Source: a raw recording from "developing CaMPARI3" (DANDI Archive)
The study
CaMPARI is a fluorescent calcium sensor that violet light converts permanently from green to red while calcium is high. It also dims reversibly on binding calcium, the opposite sign to GCaMP. To develop CaMPARI3, CaMPARI1 and candidate variants were expressed in mice with viral vectors and compared by two-photon imaging of the living visual cortex.

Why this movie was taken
It is one of many recordings for comparing variants. Here, CaMPARI1 variant 12 was delivered by retro-orbital injection of a PHP.N-capsid virus (mouse phpV12-6, P60, sex unknown). Imaging was at 950 nm, 130 µm deep by the recording's name, during visual stimulation of unstored type and timing. Left: fluorescence. Right: same area, dimming below each pixel's 85th percentile over the clip, in noise units (1 black, 16 white), so a calcium rise would appear white. Raw frames 1-1800 of 9640 (30 Hz), 12 averaged per frame: 150 frames, 0.4 s apart, 0-59.6 s. A 172x172 px crop of 512x512, enlarged 2-fold; no scale. Smoothed in time and space, more strongly in space on the right. Crop and excerpt were placed using the clearest local dip in the authors' traces, so not a random sample. Motion and bleaching are uncorrected; these, stray light, vessel shadows and noise mottle can also show.

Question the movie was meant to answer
Does this variant's fluorescence change during visual stimulation, and if so where, when and how reversibly?

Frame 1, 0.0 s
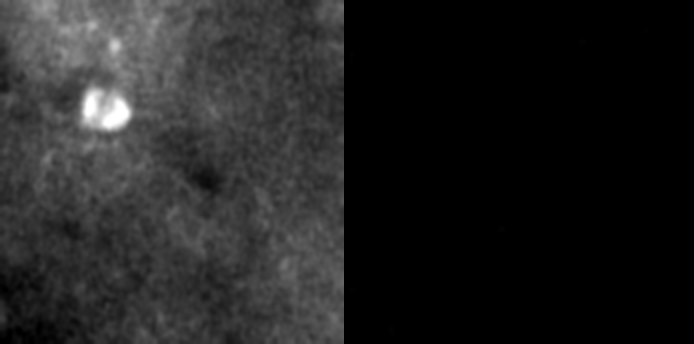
This is the upper cortex of a living mouse's visual area, probably layer 2/3 or its border with layer 1. Neurons here receive visual input, and when they spike, voltage-gated channels admit calcium, which pumps and exchangers then clear over hundreds of milliseconds or longer. CaMPARI joins a circularly permuted, Eos-type fluorescent protein to calmodulin and its M13 target peptide. Calcium makes calmodulin grip the peptide, which dims the green form until calcium unbinds. The lasting conversion also needs violet light, and none is mentioned here, so the test is of reversible dimming alone during visual stimulation.

One compact cell body far outshines everything else, so it probably carries much more sensor, although an unhealthy or autofluorescent cell could look similar. Its bright lobes flank a dimmer cleft, perhaps sensor-poor nucleus or organelles. The surrounding faint mesh is probably neuropil, the mixed dendrites and axons of many cells, and the small dark gap may be a vessel or an unlabelled soma.

The dimming map is essentially empty, so the tissue is near its bright, presumably low-calcium baseline. Bleaching would also make the opening frames brightest, so this alone does not prove the cells are silent.

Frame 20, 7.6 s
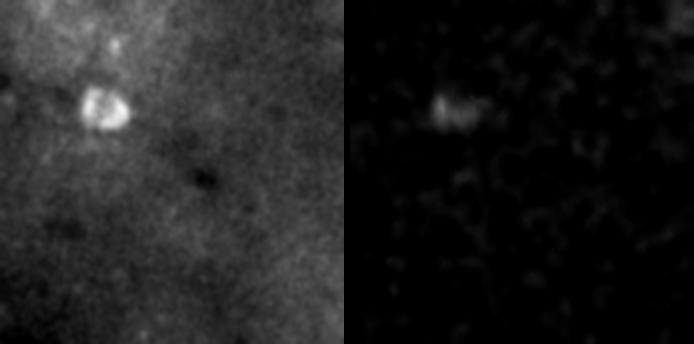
The bright cell has started to lose green fluorescence, as it would if calcium were rising and calmodulin were gripping its peptide in more of the sensor. Its loss begins soon after 4 s and reaches about 11% by 7.6 s, through both lobes and the cleft alike. The cell keeps its position and outline, so a large shift of the tissue is unlikely.

The start is not the cell's alone. The neuropil dims with it until about 5.6 s, losing about 4%, and then levels off while the soma keeps falling for two more seconds. The early part therefore suits a shared cause such as focus, stray light or blood volume, and the later part suits a process in this cell. The dimming map misses the first second or so, because it counts only falls below a baseline lower than the opening brightness.

A single spike burst would typically bring calcium up within a fraction of a second, so a fall this slow would need sustained firing. Recovery would be the telling test: unbinding calcium restores brightness, whereas bleaching largely does not. Without stimulus times, a visual response cannot be claimed.

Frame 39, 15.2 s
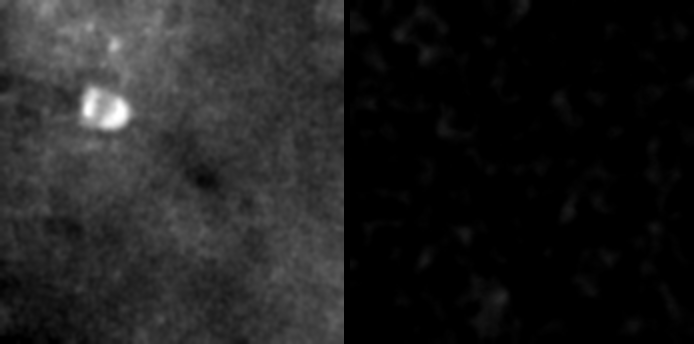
The bright cell has regained its green fluorescence, as expected if pumps and exchangers lowered its calcium and calmodulin released the sensor's peptide. Its loss bottoms out at 8.0 s, is about half recovered by 10.0 s and is gone by about 11.6 s. The map clears sooner only because it ignores small losses. Full recovery makes bleaching an unlikely cause of this dip. Its pace need not be the pace of calcium clearance: purified CaMPARI1 releases calcium at about 0.3 per second, a time constant near 3 s [PMC6202339], although variant 12 may differ.

The neuropil brightens over the same seconds, so part of the return is shared, but the soma had lost more than twice as large a fraction and has more to regain. That excess is the part best assigned to this cell.

From about 12 s the soma and neuropil dim again together, each by about 5%, and stay down to 15.2 s. The soma is no exception this time, so the new loss looks shared rather than a second calcium rise in this neuron. One reversible dip does not establish a visual response.

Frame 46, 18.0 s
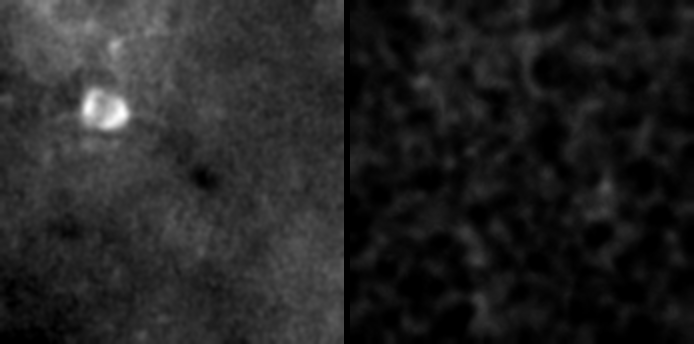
The bright cell and its neuropil keep losing green fluorescence together, with nothing to mark a second calcium rise in the cell itself. Both dim by about another 4% between about 15.6 and 16.8 s and hold there to 18.0 s. They now sit about 9% and 8% below their brightness at 11.6 s. Local activity could raise calcium in many thin dendrites and axons, but so even a loss, matched in the soma, suits falling light, bleaching, blood volume or a small focus change better. In mouse visual cortex, even calcium-blind GFP dims during drifting gratings as vessels change [PMC12119086].

The fluorescence image gives focus change some support: by 18.0 s the small dark gap is more sharply defined, and the bright spot above the cell has faded into a curved strand. The soma's brighter lobe also looks smaller, though general dimming alone would do that. Without stimulus times, neuropil activity remains possible but unproven.

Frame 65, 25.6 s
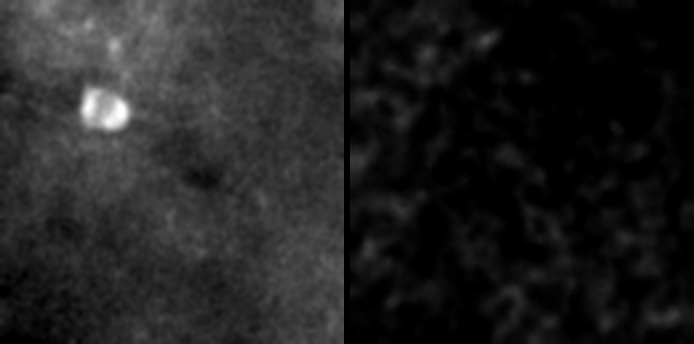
The bright cell still shows no second calcium rise of its own, and it and the neuropil regain only a little of the brightness they lost together. Both turn up between about 19.6 and 20.8 s, the soma by about 4% and the neuropil by about 2%, which leaves most of the loss since 11.6 s in place. A faint soma-shaped dimming on the map at 19.2 s goes with this upturn and hardly exceeds its surroundings. Calcium leaving dendrites and axons could brighten the neuropil, but the soma following it again suits a shared cause. The lasting part may be bleaching.

The curved strand above the soma becomes a compact spot again, and by 25.6 s the small dark gap looks broader and less sharp, which adds support for a shifting focal plane.

Weak dimming of both returns around 24.4 s. By 25.6 s it has cleared on one side of the tissue but persists on the other side and lower down. That unevenness argues against stray light alone, and could reflect slight tissue tilt or patchy activity. The cell's first dip remains the only convincing calcium candidate.

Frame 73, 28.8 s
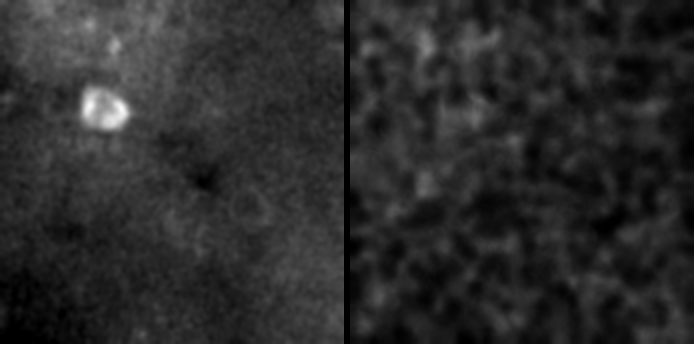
The bright cell and the neuropil around it begin to lose green fluorescence together, which suits a shared cause better than a calcium rise in this one neuron. From 26.0 to 27.6 s the neuropil carries only weak, shifting flecks. By 28.4 s dimming covers nearly the whole tissue, and by 28.8 s it is stronger, especially around and above the cell. The soma now shows a faint patch only slightly above its surroundings, so a small calcium rise within it cannot be excluded.

The tissue probably also moved slightly in depth. A second, much fainter cell emerges as a soma-sized ring below and beside the dark gap by 28.4 s, probably sensor-bearing cytoplasm around a sensor-poor nucleus. The bright cell likewise becomes more of a rim around a dim centre, supporting the earlier nuclear reading of its cleft. Calcium dimming would not make a new outline appear, though widespread neuropil activity could coincide with the movement.

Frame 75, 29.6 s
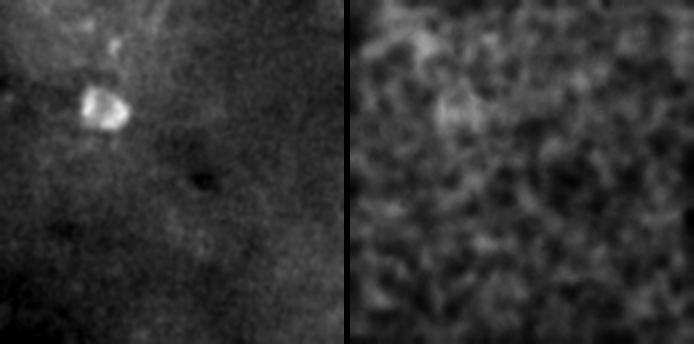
The bright cell and its neuropil keep losing green fluorescence, and the cell now stands out a little more from its surroundings. Its dimming strengthens from a faint partial patch at 28.8 s to one filling most of the soma by 29.6 s, while the neuropil dims across nearly the whole tissue, least near the dark gap. A modest calcium rise, with more calmodulin gripping its peptide, would do this. However, a shared fractional loss would also show more clearly in such a sensor-rich cell, and neuropil toward the tissue edge above it dims about as much.

The tissue probably shifts in depth again: the second cell's ring has nearly vanished by 29.6 s and the dark gap becomes more compact and sharply edged. The ring's loss leaves no matching ring of dimming, so it looks more like this cell leaving focus than its calcium rising. Whether the bright soma outlasts or outgrows the neuropil's dip should help separate these readings.

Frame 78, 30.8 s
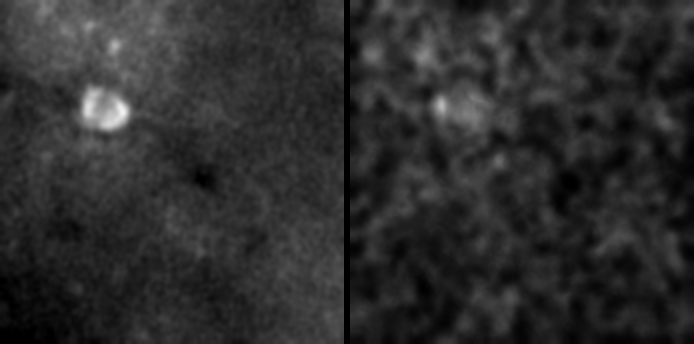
The bright cell and its neuropil have both passed the bottom of this dip and begun to brighten, so the separation I hoped for is only slight. The neuropil turns at about 29.6 s and the soma at about 30.0 s, and by 30.8 s each has regained only a small part of its loss. From 27.6 s to its lowest point the soma lost about 11% and the neuropil about 6%, roughly the ratio seen in the earlier shared swings. A modest calcium rise in this neuron could add to a shared loss, but it is not needed to explain most of it.

On the map, the dimming concentrates at the edge away from the dark gap from 30.4 s. Compared with a few seconds earlier, however, both lobes and the centre have lost nearly equal fractions, so calcium is not being held at one edge. The hot spot probably marks a cell lying slightly displaced from its earlier position. In support, the soma rounds into a more even rim about its dim centre, and a faint arc of the second cell seems to return. This remains a less convincing calcium candidate than the first dip.

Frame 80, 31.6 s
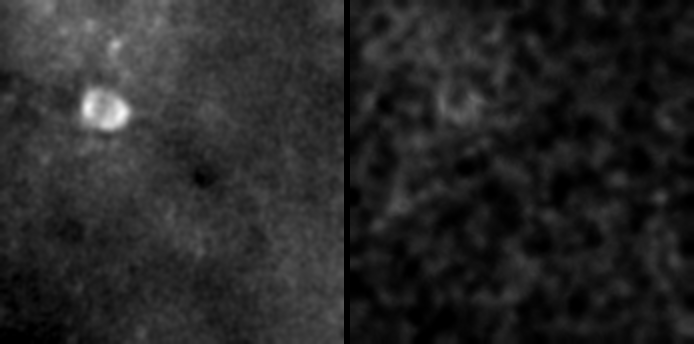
The bright cell regains some of its green fluorescence but lags the neuropil. By 31.6 s it has made up only about a third of its loss since 27.6 s, while the neuropil has made up about half. A little calcium still bound to the sensor would do this, since CaMPARI1 releases it slowly, but so would a cell that has settled at a slightly different depth. The excess is only a few percent, not far above the scatter of the trace.

The map shows a faint, incomplete ring, and its hot spot at the far edge fades without spreading inward, which suits slight movement settling better than local calcium. The ring is what remains above the noise in the sensor-rich rim, so it does not mean that the centre has fully recovered. The second dip is thus only partly reversed so far, mostly shared, and a weaker calcium candidate than the first.

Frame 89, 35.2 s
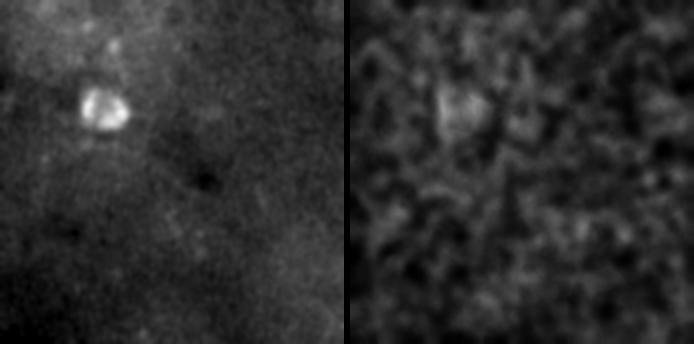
The bright cell stays modestly dimmed between its dips and then begins to lose green fluorescence again. From 32.0 to 34.8 s it sits about 6 to 7% below its level at 27.6 s, while the neuropil is only about 2 to 3% below. The loss is even through the lobes and the centre, although only thin strips on opposite sides of the soma rise above noise on the map. Such evenness fits a small, lasting calcium elevation or a slight depth change better than a sideways shift, which would dim one edge and brighten the other.

From 34.8 s the soma falls more clearly, and by 35.2 s the map shows dimming over most of it, a little above surroundings that have dimmed widely too. A calcium rise through the cytoplasm would fill the cell this way, perhaps as part of wider network activity. However, any shared loss would also show best in this sensor-rich cell, and the dark gap lengthens while the soma's cleft sharpens, so a small depth shift is again likely. The test is whether the soma now deepens independently of the neuropil.

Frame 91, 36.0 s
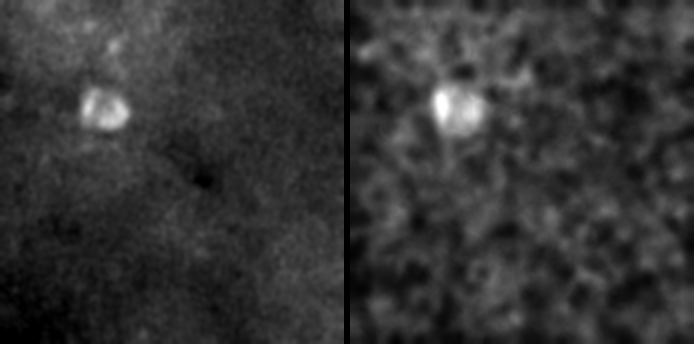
The bright cell now loses green fluorescence sharply and largely on its own, as expected if it fired a burst and calcium drove calmodulin onto its peptide in much of the sensor. It dims by about 6% between 35.2 and 36.0 s, while the neuropil loses only about 1.5%. That meets the test set at 35.2 s: the shared swings so far have dimmed the soma only about 1.2 to 2 times as strongly as the neuropil, not four times. The sub-second fall, though blurred by time smoothing, also suits spiking better than bleaching.

The two lobes and the cleft lose nearly equal fractions of their light, as they would if calcium rose throughout the soma. On the map the lobes stand out because they hold more sensor, and the lobe away from the dark gap stands out most, where slight movement may add a little. The soma and dark gap hold nearly still, making this a calcium candidate at least as good as the first dip, pending recovery.

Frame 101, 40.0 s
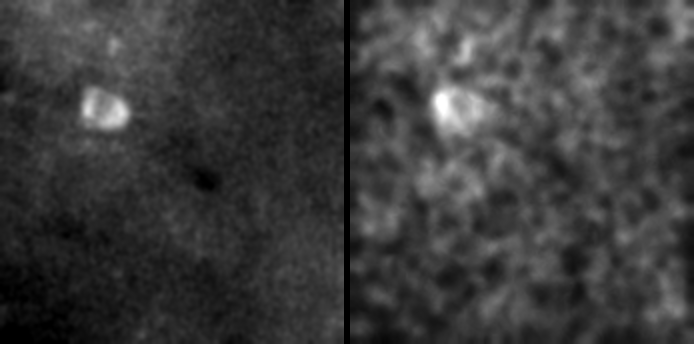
The bright cell reaches the bottom of its third dip at about 36.4 s and then recovers slowly and incompletely, as expected if firing eased while calcium was still leaving the cell and its sensor. It stays near the bottom for over a second, and by 38.8 s has regained roughly half of the drop since 34.8 s. A slow return could come from the sensor itself, since CaMPARI1 lets calcium go over several seconds. This partial recovery makes bleaching an unlikely main cause. On the map, dimming takes a rim-like form from 36.8 s, which partly reflects the richer sensor there.

By 40.0 s the soma dims again, but so does the neuropil, by about 2.7% against about 3.5% for the soma. That is the ratio of an ordinary shared swing, and the soma's excess over its neuropil hardly changes. This second trough therefore needs no renewed spiking, and suits a shared change in depth, light or blood volume riding on the tail of the third dip. The cell's own loss is still present beneath it.

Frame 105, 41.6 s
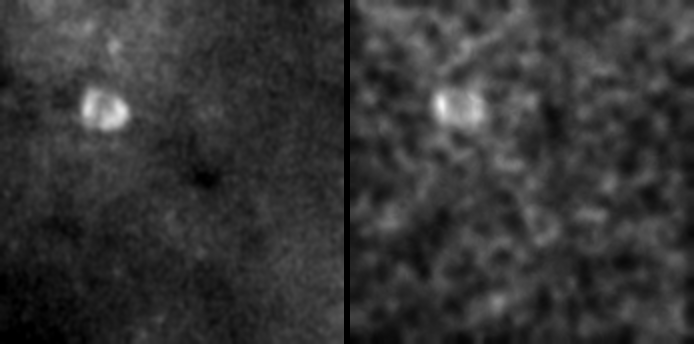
The bright cell and its neuropil pass the bottom of the shared trough together, at about 40.4 s, and start to brighten in step. By 41.6 s the soma has regained about 3% and the neuropil about 1.5%, again the ratio of a shared swing. Nothing here calls for renewed spiking. The soma looks longer-lasting on the map because it holds more sensor and began the trough already dimmed by its third dip.

That earlier, private loss is still there. The soma remains about 4% darker than its neuropil would predict, down from about 6% at 36.4 s, and the excess is only slowly shrinking. Calcium still leaving the cell or the sensor would account for this, although a small displacement could add to it.

The bright spot above the cell, possibly a neuronal process, also dims and partly recovers. Calcium in a dendrite or a small focus change could do that, and nothing here links it to this soma.

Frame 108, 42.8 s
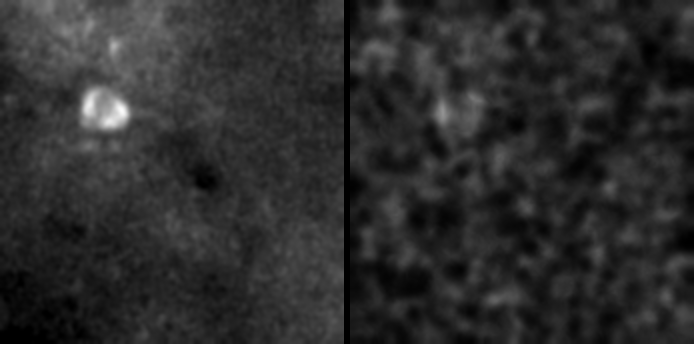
The bright cell regains more of its green fluorescence, as expected if calcium had fallen and calmodulin was releasing the sensor's peptide. By 42.8 s it is back to about the brightness it had just before the third dip. The fluorescence lost in that dip is thus reversible, again arguing against bleaching as its cause.

The neuropil brightens over the same second by about 2.7% while the soma gains about 5%, so most of this recovery is shared and need not be calcium. The soma's excess over its neuropil shrinks to about 2%, the part that could still be bound calcium. The map keeps faint residues on two opposite sides of the soma, where slight displacement may add to what remains of the dip. Faint specks, perhaps processes, appear just below the soma from 42.4 s and the spot above it brightens, which suits a small return in depth.

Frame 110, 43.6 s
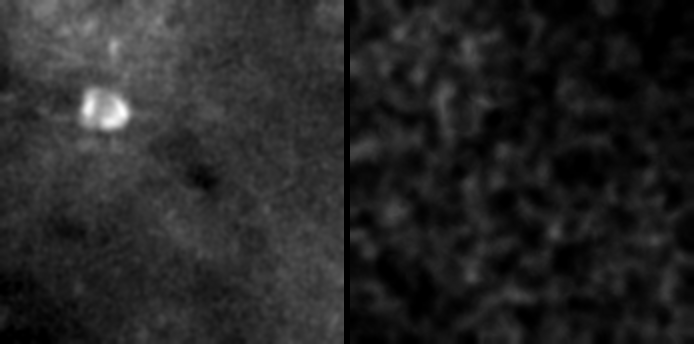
The bright cell has nearly finished recovering from its third dip, so most of its sensor is probably calcium-free again. Its excess loss over the neuropil, about 6% at 36.4 s, has shrunk to about 1% by 43.6 s. A return spread over some seven seconds is slow for calcium clearance after one burst. It could reflect tapering firing, heavy calcium buffering by abundant sensor, or slow release from calmodulin.

The neuropil brightens over the same interval, so much of this last step is shared. The dimming map is nearly blank, but blank does not mean undiminished: the soma is still about 12% and the neuropil about 10% below their brightness at 0.0 s. So similar a lasting loss suits bleaching or a slow focus change across the tissue, not calcium.

Slight movement probably continues: a dim, soma-sized area beside the dark gap becomes clearer, perhaps an unlabelled cell or vessel. The specks below the soma fade, so they were more likely a brief movement effect than the processes I suggested.

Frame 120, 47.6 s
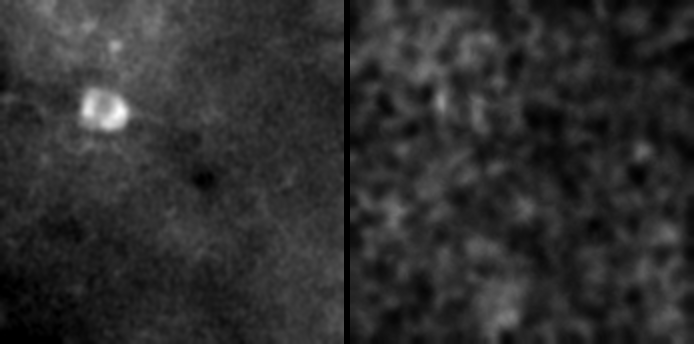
The bright cell completes its recovery and then follows its neuropil through a shared dimming, with no sign of renewed firing strong enough to dim its own sensor. At 44.4 to 44.8 s the soma is as bright as its neuropil predicts, so the third dip has left no private loss. Both remain about 7 to 8% below their brightness at 11.6 s, which is a shared and lasting loss.

From about 45 s both dim, briefly recover near 46.8 s and dim again by 47.6 s, the soma by about 5% overall and the neuropil by about 4%. Scattered activity in dendrites and axons could dim the neuropil, but the soma moving with it suits depth, light or blood volume. On the map the soma shows only thin strips on two opposite sides by 47.6 s, although the whole cell has dimmed a little. The dark gap also becomes smaller and rounder, and the soma-sized dim area beside it less distinct, which again suits a small depth shift.

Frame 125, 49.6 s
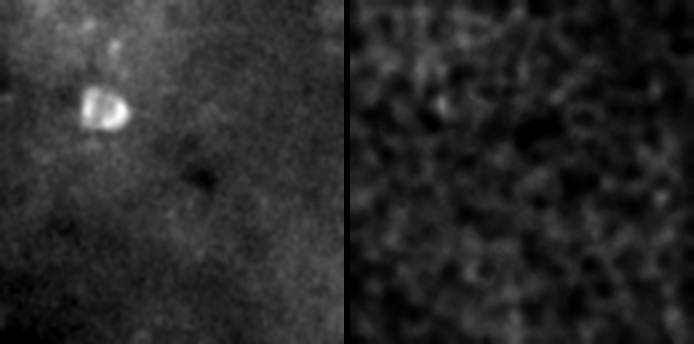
The bright cell shows at most a brief, small loss of green fluorescence before brightening again, and it does so in step with its neuropil, so I see no convincing new burst. On the map the strips on its two opposite sides strengthen at 48.0 s, join through weak dimming across the soma by 48.4 to 48.8 s, then fade, leaving one small patch on the far lobe by 49.6 s. A few spikes could bind calcium to a little of the sensor this way, but the signal stays far below the third dip.

A shared change with slight displacement explains it better. Beside the dimmed far lobe, the soma's lower outer edge is at its brightest level from about 48.4 s, and calcium should not spare one edge of the same cytoplasm. The cleft also sharpens as the cell becomes more angular, and the dark gap broadens. The soma gains about 3% and the neuropil about 2% from 48.0 to 49.6 s, so this short dip is reversible, though the slower loss since the opening remains.

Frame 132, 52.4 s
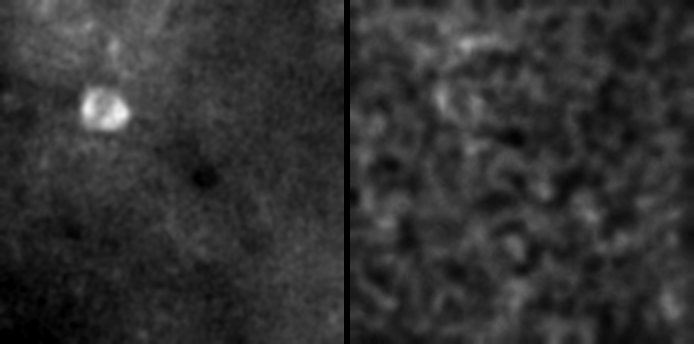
The bright cell first brightens to its best level since about 44.8 s, then loses a little green fluorescence along with its neuropil. The residual patch on its far lobe fades through 50.4 s and is gone by 51.2 s, when that edge is among the least dimmed places in the tissue. An edge swinging from dimmed to brightest supports my reading of that patch as displacement rather than calcium.

From 52.0 s weak dimming spreads through most of the neuropil and strengthens by 52.4 s, with an arc above the cell as strong as anything in the soma. The soma loses about 5% from 51.2 s and the neuropil about 3%, a ratio typical of the shared swings. The map marks only two opposite strips in the soma, although the centre dims as well. Widespread activity in dendrites and axons is possible, but the cleft opens into a rounder dim centre within a rim, and the dark gap becomes compact and round, so another small depth shift is likelier. Similar shared dimming preceded the second and third dips, so a burst would have to show as the soma deepening beyond its neuropil.

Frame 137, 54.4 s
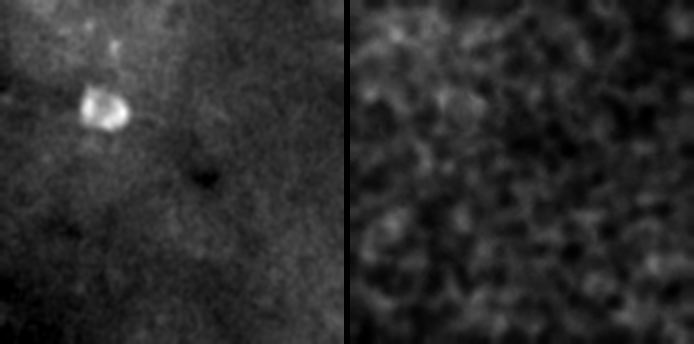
The bright cell produces no new burst that its sensor reports, so its calcium probably stays near resting level. The test set at 52.4 s fails: the soma dims only about another 1% to 53.2 s, no more than its neuropil predicts, and then both brighten. The loss is spread through the rim and the centre, although the map shows mainly two opposite strips. A weak disc fills the soma by 54.4 s, but it barely exceeds its surroundings. A few spikes could lie beneath that, though nothing separates them from noise.

The neuropil's shared dimming peaks around 52.8 to 53.2 s. By 54.4 s it has mostly cleared around and beyond the dark gap, but lingers above the cell. That unevenness could be patchy activity in dendrites and axons, yet slight tissue tilt fits too, because the dark gap broadens and the spot above the cell becomes compact and bright again. Two small dimmed spots below the soma, clearest at 53.2 to 53.6 s, largely fade by 54.4 s. They could be processes, but are too weak to interpret as calcium signals.

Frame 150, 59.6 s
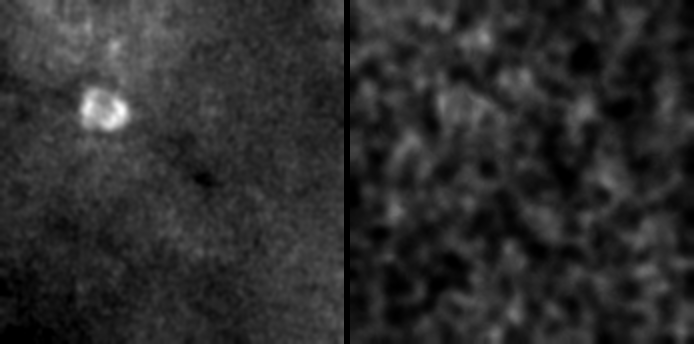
The bright cell ends the minute without another clear burst, so its calcium probably stays near resting level. It brightens with its neuropil to about 55.6 s and then dims by about 3%, ending no more than 1 to 2% below what the neuropil predicts. A faint soma patch on the map at 58.8 to 59.6 s barely exceeds the neuropil's shifting flecks, which look coarser at the end, probably because time smoothing has fewer frames to use there. A few spikes could hide beneath this, but the soma also becomes a rounder rim about a dim centre and the dark gap shrinks, as in earlier depth shifts.

Two kinds of change emerge over the minute. The cell dimmed beyond its neuropil twice, near 8 s and 36 s, by about 6% each time, and recovered over seconds, as a calcium sensor should. The whole tissue also fluctuated together and drifted down, leaving the soma about 15% and the neuropil about 12% below their opening brightness, which suits bleaching or slow focus change. Whether vision drove any of the cell's own dips needs stimulus times and repeated trials.

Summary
Neurons admit calcium through voltage-gated channels when they spike, then pump it out. Calcium makes CaMPARI's calmodulin grip its target peptide, which dims the green protein until calcium leaves. One sensor-rich cell dominated this patch of visual cortex. Twice it dimmed clearly beyond its neuropil, by about 6% each time. The first excess built from about 5.2 to 8.0 s and was gone by 11.6 s. The second, the third dip in my notes, rose within about a second at 35.2-36.4 s and faded by about 44 s. Both spread evenly through the soma, as calcium would.

Soma and neuropil also rose and fell together many times, including most of the dip at 28.8-31.6 s and all of the apparent rebound at 40 s. Outlines sometimes changed with these swings, so depth shifts probably contributed. Beneath them lay a lasting loss: the soma ended about 15% and the neuropil about 12% below their opening brightness. That suits bleaching or slow focus change. The dimming map hides much of it, because its baseline is lower than the opening brightness.

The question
The movie answers this partly. The variant's fluorescence does change, in one soma, and the cell's own losses reverse within seconds. The frame at 36.0 s is the best evidence: in 0.8 s the soma lost about 6% and its neuropil about 1.5%. Patches of neuropil the size of the soma showed no comparable private dip. The 28.8 s frame shows the contrasting pattern, with soma and neuropil dimming together and a second cell's ring appearing, so movement is probable there.

Calcium is likely for the third dip and plausible for the slower first, but neither is proven, and the clip was chosen for a clear dip. With no stimulus times or repeats, it cannot show that vision drove any dip.

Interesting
1. Shared dimming came with or just before each of the cell's own dips. It could be depth shift, stray light, widespread activity or blood volume: in mouse visual cortex, calcium-blind GFP also dims during drifting gratings [PMC12119086]. The overlap is clear, but the cause is not. Tracking running and pupil, with a calcium-insensitive second fluorophore, would help separate these.

2. The third dip took about seven seconds to fade. Purified CaMPARI1 releases calcium with a time constant near 3 s [PMC6202339], so slow release, calcium buffering by abundant sensor, or tapering firing could explain it. I have low to moderate confidence, since a shared swing overlies the tail. Electrical recording from cells with different sensor levels, and kinetics of purified variant 12, would test it.

3. One cell far outshines the faint ring-shaped cell seen at 28.8 s. Uneven viral uptake or promoter activity could cause this, as could poor health, autofluorescence or focal depth. Its reversible private dips favour functioning sensor over plain autofluorescence. A depth stack, emission spectra and later staining for sensor, cell type and stress would distinguish these.

